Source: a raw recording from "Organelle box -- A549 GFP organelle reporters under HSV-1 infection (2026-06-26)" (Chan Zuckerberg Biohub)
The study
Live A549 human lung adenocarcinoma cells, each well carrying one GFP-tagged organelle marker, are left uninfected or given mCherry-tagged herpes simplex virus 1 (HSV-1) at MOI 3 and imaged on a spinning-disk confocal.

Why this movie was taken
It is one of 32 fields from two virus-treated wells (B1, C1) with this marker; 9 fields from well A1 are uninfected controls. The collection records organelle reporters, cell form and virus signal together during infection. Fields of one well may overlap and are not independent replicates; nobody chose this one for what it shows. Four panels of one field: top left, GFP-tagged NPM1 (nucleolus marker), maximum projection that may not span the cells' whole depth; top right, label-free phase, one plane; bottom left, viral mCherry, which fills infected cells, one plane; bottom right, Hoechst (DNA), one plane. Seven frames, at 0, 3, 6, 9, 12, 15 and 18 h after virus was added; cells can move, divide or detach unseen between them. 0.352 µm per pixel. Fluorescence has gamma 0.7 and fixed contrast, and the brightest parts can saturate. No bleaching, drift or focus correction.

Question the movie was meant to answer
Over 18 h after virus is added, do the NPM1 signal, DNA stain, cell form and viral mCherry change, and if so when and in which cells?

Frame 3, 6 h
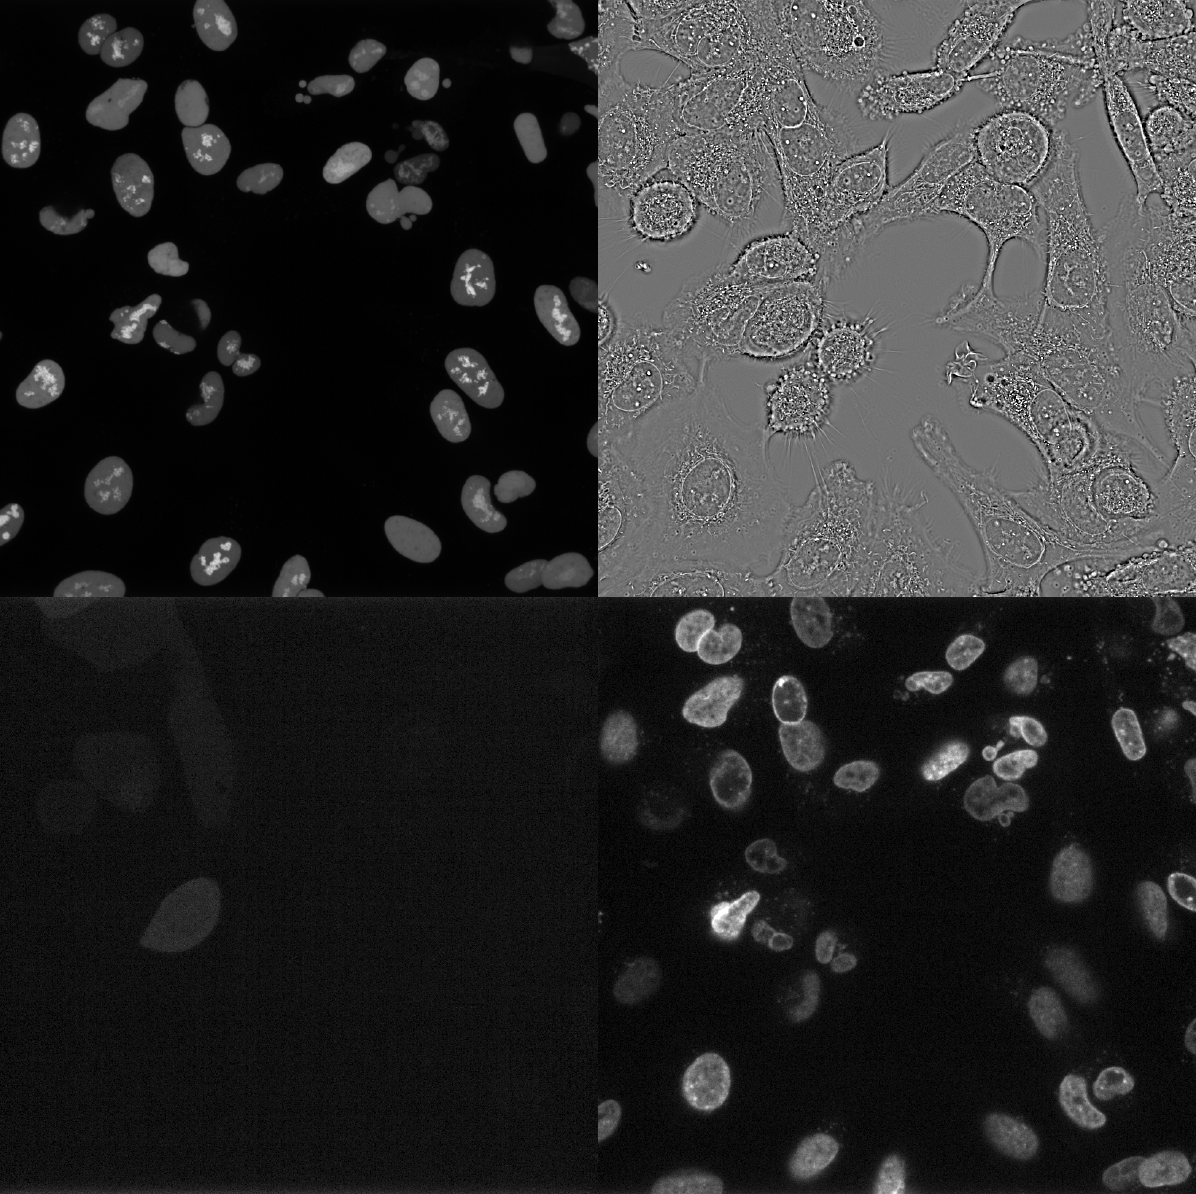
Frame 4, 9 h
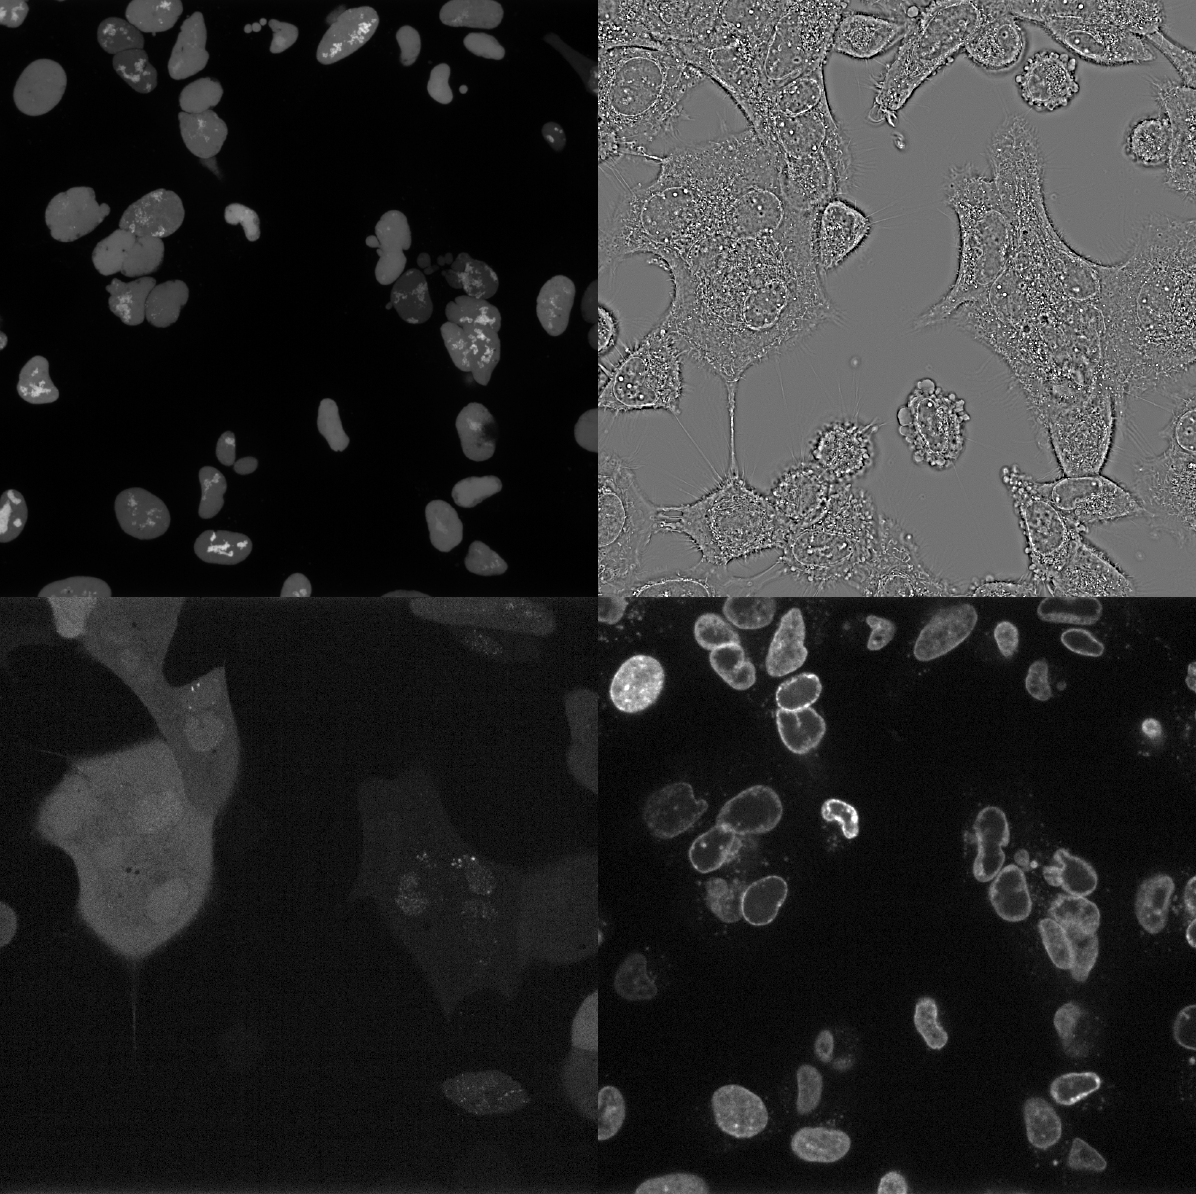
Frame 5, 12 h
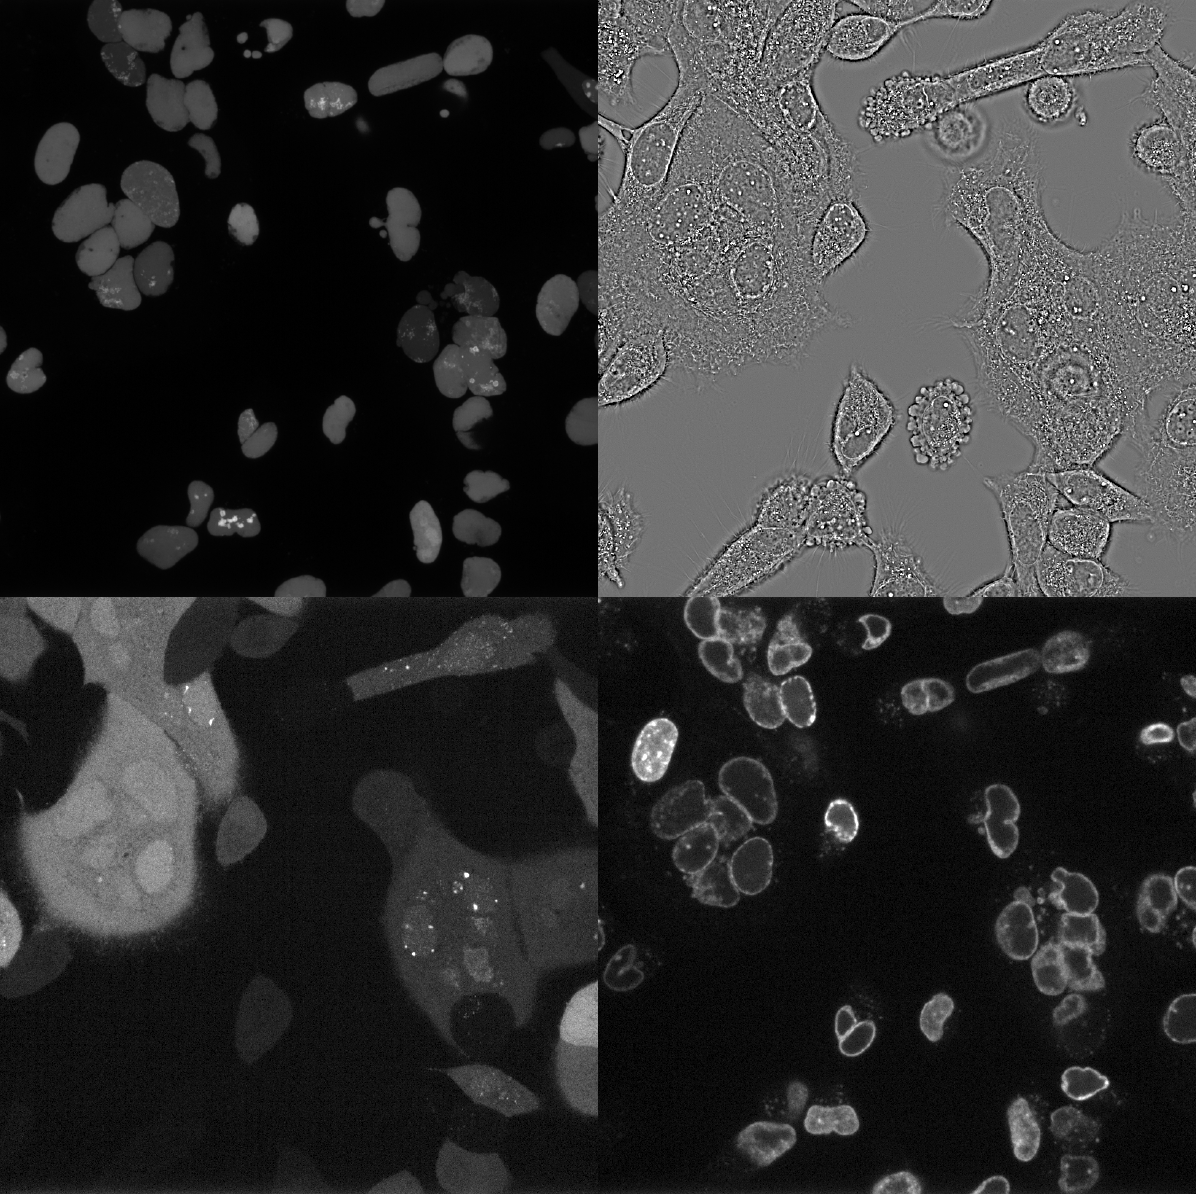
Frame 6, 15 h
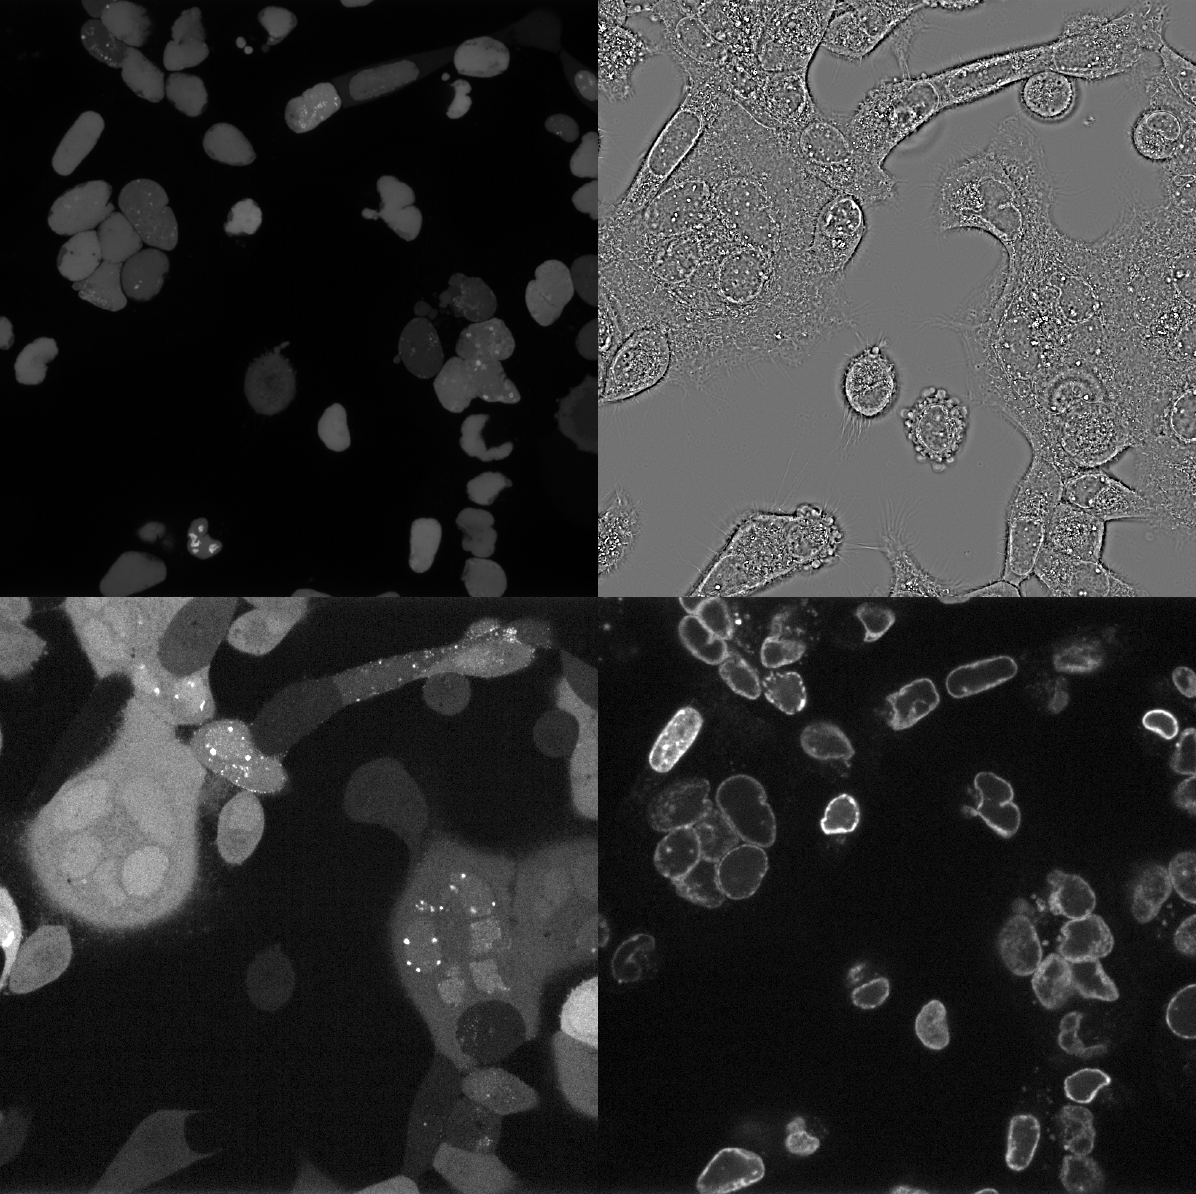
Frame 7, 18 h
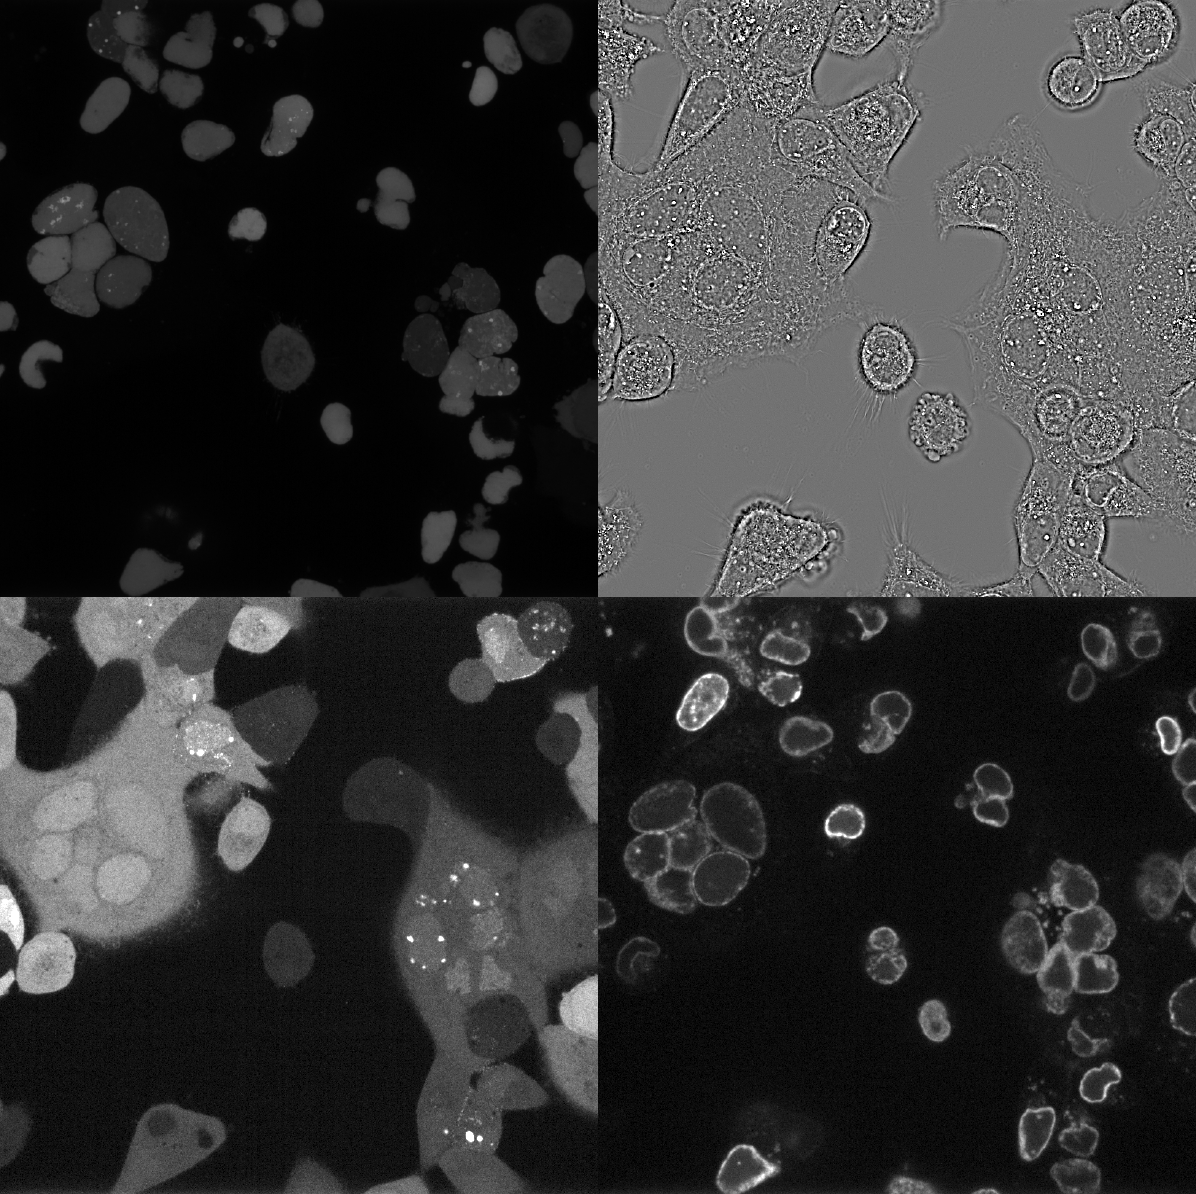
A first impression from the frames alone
NPM1-GFP fills whole cells while a rimmed nucleus remains. Seen: at 12 h GFP in the cell below the centre lay in two small nuclei; at 15 and 18 h it fills the whole rounded body, while Hoechst still shows a small rimmed nucleus. The right-edge cell also has strong cytoplasmic GFP and a depleted nucleus. Known: mitosis disperses NPM1, but no condensed chromosomes are visible here. Inference: the nuclear envelope may have ruptured or become leaky, or NPM1 import and retention may have failed. It happens in a weakly and a strongly mCherry-positive cell, so it does not simply follow reporter level. The loss is of nuclear confinement, a step beyond nucleolar dispersal.

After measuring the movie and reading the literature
Nuclear protein fills some herpes-infected cells late
By 18 hours after herpes simplex virus was added, 19 cells in four infected fields had let a normally nuclear protein (NPM1) spread through the whole cell while a DNA-stained nuclear outline was still there, and nothing like it was seen in two uninfected fields except around cell division.

The test that would settle mechanism, a nuclear-envelope marker with an independent NLS reporter and a viability dye, cannot be run on these data. What follows is about where NPM1 goes, not why.

NPM1 normally sits in nucleoli, and HSV-1 is known to redistribute it. Here, in some cells, it leaves the nucleus while the nucleus remains. In the isolated cell below the centre, GFP is 0.187 in the nucleus and 0.001-0.002 in the cytoplasm at 12 h, and 0.071 and 0.066-0.068 at 15 h. The right-edge cell does the same. The fluorescence follows the cell outline, and Hoechst shows no condensed chromosomes at the sampled times.

By eye, clear cases number 1 at 12 h, 9 at 15 h and 19 at 18 h in four infected fields, against about 115 segmented nuclei; 8 of the 19 are cut by the frame edge. All 9 clear at 15 h stay filled at 18 h. All three other infected movies show it; two uninfected movies do not, outside cells that are dividing or look freshly divided. Cytoplasm/nucleus ratio is 0.52-1.58 in 18 measured cells. Control mitoses give similar ratios but compact, saturated Hoechst (9-237 pixels in 4 of 4, against 0 in 17 of 18 events). Nuclear GFP fell to 0.14-0.49 of its prior value in 13 of 13 cells traced, and mCherry stayed at 0.83-1.64 in 12 of 13.

Some results cut the other way. Projected GFP totals were stable in two isolated cells but fell in three and rose in one. The automatic rim measure did not confirm the Hoechst rim in most cells, so that is a visual judgement. One cell leaked partially before filling, and at least three large multinucleate cells never released NPM1. One infected-field cell had cytoplasmic GFP with bright nucleoli from 9 h.

Maximum projection against single-plane Hoechst could exaggerate cytoplasmic signal over a nucleus. It could not make GFP fill cytoplasm away from any nucleus in isolated cells that were dark there 3 h earlier. Edge cells are weaker evidence.

The best reading is a late barrier, import or retention failure (about 60%), with an early phase of dying the chief rival. All nuclear bodies emptied in 4 of 4 cells that showed two, but only one clearly has separate nuclei. Envelope impairment late in HSV-1 infection is already described by electron microscopy. What may be new is its live, single-cell counterpart seen with NPM1; a key B23 paper (cited) could not be read.

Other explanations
1. Mitosis or early G1, about 5%. Test: Hoechst. Four of 4 control mitotic figures had 9-237 saturated Hoechst pixels and rim/core 0.51-0.52; events had 0 in 17 of 18 (3 pixels in one) and rim/core 0.60-1.47. Two control early-G1-like cells re-confined NPM1 in 3 h; 0 of 9 infected events did between 15 and 18 h. An unseen aborted division is not strictly excluded. One infected-field cell at the main top right has cytoplasmic GFP with bright nucleoli from 9 h and does not fit the pattern; it is not counted.
2. Dying cell (energy loss, apoptosis, early permeabilisation), about 25%, overlapping the main explanation. For: many events are rounded. Against gross leakage: mCherry kept in 12 of 13. The exception (C_1_4 near 95,490) read 0.21, probably because the spot sat at the nuclear margin; mCherry there looks bright in a check, but it is reported as measured. One condensed dead cell in C_1_11 was excluded.
3. NPM1-specific export or capture, intact envelope: about 10%, no second nuclear protein imaged.
4. Overlap, projection or display artefact: under 2% for the isolated cells.
Reporter level alone does not explain it: weak and bright mCherry cells both show it.

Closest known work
Nearest opened: PMC6584977 (opened). HSV-1 infected Vero cells, electron and super-resolution microscopy: late pore dilation and nuclear envelope impairment; cites earlier breakdown reports. Same: late barrier failure in HSV-1. Differs: fixed cells, no live nuclear protein, no NPM1. Left as possibly new: following single live cells from confined to whole-cell NPM1, its timing and its frequency.
PMC3019417 (opened): UL24 redistributes B23/NPM1; whole-cell filling not described in this abstract.
PMC10535440 (passages): restates B23 redistribution and cites Lymberopoulos 2011 (B23 dispersal and nuclear egress), which I could not read and which could contain this.
PMC5923502 (passages): nucleolar NOP53 goes to the cytoplasm with HSV-1, NES-dependent; a different protein.
PMC5676043 (passages): tagged host proteins in live HSV-1 infection; no matching passage found.
PMC4704560 (abstract only): NPM1 binds US11.
PMC10718459, PMC8706699 (word search): nothing matching.

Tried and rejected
Automatic ring C/N with cut-off 0.5 found control mitoses and some events but missed cell A; a C/N>0.3 count over four infected fields (1, 3, 8, 16 nuclei at 9, 12, 15, 18 h) rises but mixes in mitotic, dying and edge cells, and control A_1_5 reached 5 at 12 h, so it is not by itself specific. Cytoplasm in a check was taken only from GFP-positive ring pixels, which biases C/N upward; the usable confined nuclei still gave none. Dim-GFP area detection returned mostly nuclear edges. Mask C/N for B (0.12-0.13) mixed in background, so spots were used. For one B_1_5 cell two sets of crops were off target; corrected in a check. Nuclear swelling: some event nuclei grew, confined nuclei changed by median 1.08 and 1.02, with segmentation errors; not claimed. The earlier wording 'within one 3 h interval' and 'total GFP conserved' was narrowed.

